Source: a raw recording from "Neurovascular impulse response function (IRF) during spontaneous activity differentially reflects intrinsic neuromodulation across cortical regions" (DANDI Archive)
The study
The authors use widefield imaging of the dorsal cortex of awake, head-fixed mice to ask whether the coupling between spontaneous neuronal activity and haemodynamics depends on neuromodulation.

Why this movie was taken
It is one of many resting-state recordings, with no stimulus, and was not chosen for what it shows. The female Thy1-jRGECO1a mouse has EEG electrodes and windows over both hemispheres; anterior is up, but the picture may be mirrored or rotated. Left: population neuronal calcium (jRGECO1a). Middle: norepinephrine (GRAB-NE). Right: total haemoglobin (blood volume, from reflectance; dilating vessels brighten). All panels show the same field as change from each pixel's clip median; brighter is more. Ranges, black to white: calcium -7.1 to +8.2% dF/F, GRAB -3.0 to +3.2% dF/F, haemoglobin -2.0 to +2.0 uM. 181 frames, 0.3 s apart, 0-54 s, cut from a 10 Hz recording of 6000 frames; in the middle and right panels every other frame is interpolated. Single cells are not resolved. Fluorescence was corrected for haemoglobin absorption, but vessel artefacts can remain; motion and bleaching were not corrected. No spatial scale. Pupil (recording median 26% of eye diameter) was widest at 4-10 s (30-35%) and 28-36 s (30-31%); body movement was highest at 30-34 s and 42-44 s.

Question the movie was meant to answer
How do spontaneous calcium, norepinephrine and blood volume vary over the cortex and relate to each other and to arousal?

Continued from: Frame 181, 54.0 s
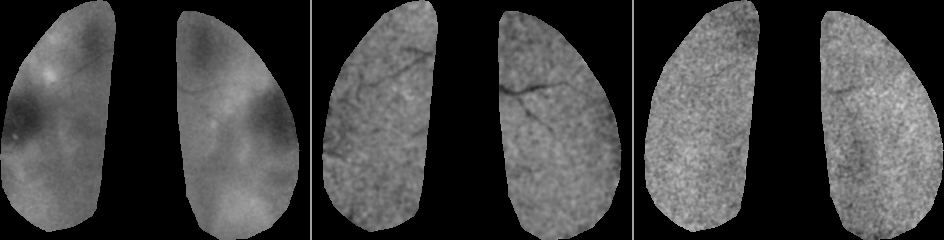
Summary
Cortical pyramidal neurons generate patchy activity even without a stimulus, probably through thalamic and callosal drive. Locus coeruleus norepinephrine acts more broadly, and arterioles integrate both influences. Here calcium formed lateral and anterolateral patches. Anterolateral cortex usually acted with its mirror site (r = 0.69), whereas the lateral cortices often fired together (12.3, 39.9, 42.0 s) but also alone or in turn (13.8, 34.5–34.8, 48.0–48.6 s). Local bursts usually lasted about 0.6 s. Two whole-cortex surges, each near +5%, came as the pupil widened (4.8–6.0 s) and with the highest movement (30.9–31.5 s).

Blood volume swung mainly as a whole: low near 19.2, 25.8, 34.8, 46.2 and 48.0–48.6 s, raised near 20.4, 23.4, 33.6 and 50.4–51.0 s. Drops in single samples at 2.4 and 44.4 s are too abrupt to trust as vascular. GRAB-NE peaked at 7.8, 29.4, 33.0 and 53.4 s, about 1–3 s after broad calcium activity, and tended to move opposite to blood volume (r about -0.5).

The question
The movie answers this better than single frames suggest. Calcium is focal and fast; GRAB-NE and blood volume are broader. Once the whole-cortex swing is removed, blood volume rises where calcium burst, by only about 0.1 uM, 0.6–1.2 s later (r = 0.3; chance about 0.12), and the same lag appears in a second recording of this mouse. Clear cases follow 5.1, 9.9 and 31.2 s; others, such as 39.9 s, show none. Whole-cortex calcium predicts GRAB-NE better than blood volume, with GRAB-NE lagging by 1.2–1.8 s.

Averaged over the 2 s behavioural bins, pupil size correlates with calcium and with GRAB-NE (r about 0.6 each), calcium tending to lead, but not with blood volume. Movement correlates modestly with calcium. Strong lateral bursts at 39.9 and 52.5 s still occur outside the arousal peaks.

Norepinephrine-driven constriction could explain the GRAB-NE and blood volume opposition. In one clip of a mutant sensor the opposition was much weaker, but vessel flips, ring-like patches and swings of about ±1% remained. Small or vessel-weighted GRAB-NE changes here are therefore unreliable; the peaks at 7.8, 29.4 and 53.4 s are better supported. One minute cannot establish causation.

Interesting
1. Local neurovascular coupling is present but buried under whole-cortex swings. I am fairly confident of the average lag, much less of any single burst. Test: fit haemodynamic responses to the full recording with the global signal modelled separately, and image arteriole diameter.

2. GRAB-NE trails broad calcium activity. Sensor lag, cortex and locus coeruleus sharing an arousal input, or leftover haemodynamics could each cause this; elsewhere, locus coeruleus spikes precede somatosensory depolarisation and pupil dilation (PMC7963470). Moderate confidence. Test: record locus coeruleus spikes or axonal calcium together with a mutant sensor.

3. Calcium collapses almost everywhere at 37.5 s and is back by 37.8 s, with structured foci. A shared down-state is possible, but a disturbed frame is likelier, and the other two signals were not sampled then; low confidence. Lateral cortices firing 0.3–0.6 s apart (34.5, 48.0, 52.5 s) are real events in the frames, but activity this fast is undersampled at 0.3 s. Check both in the full 10 Hz data, raw illumination records and simultaneous EEG.

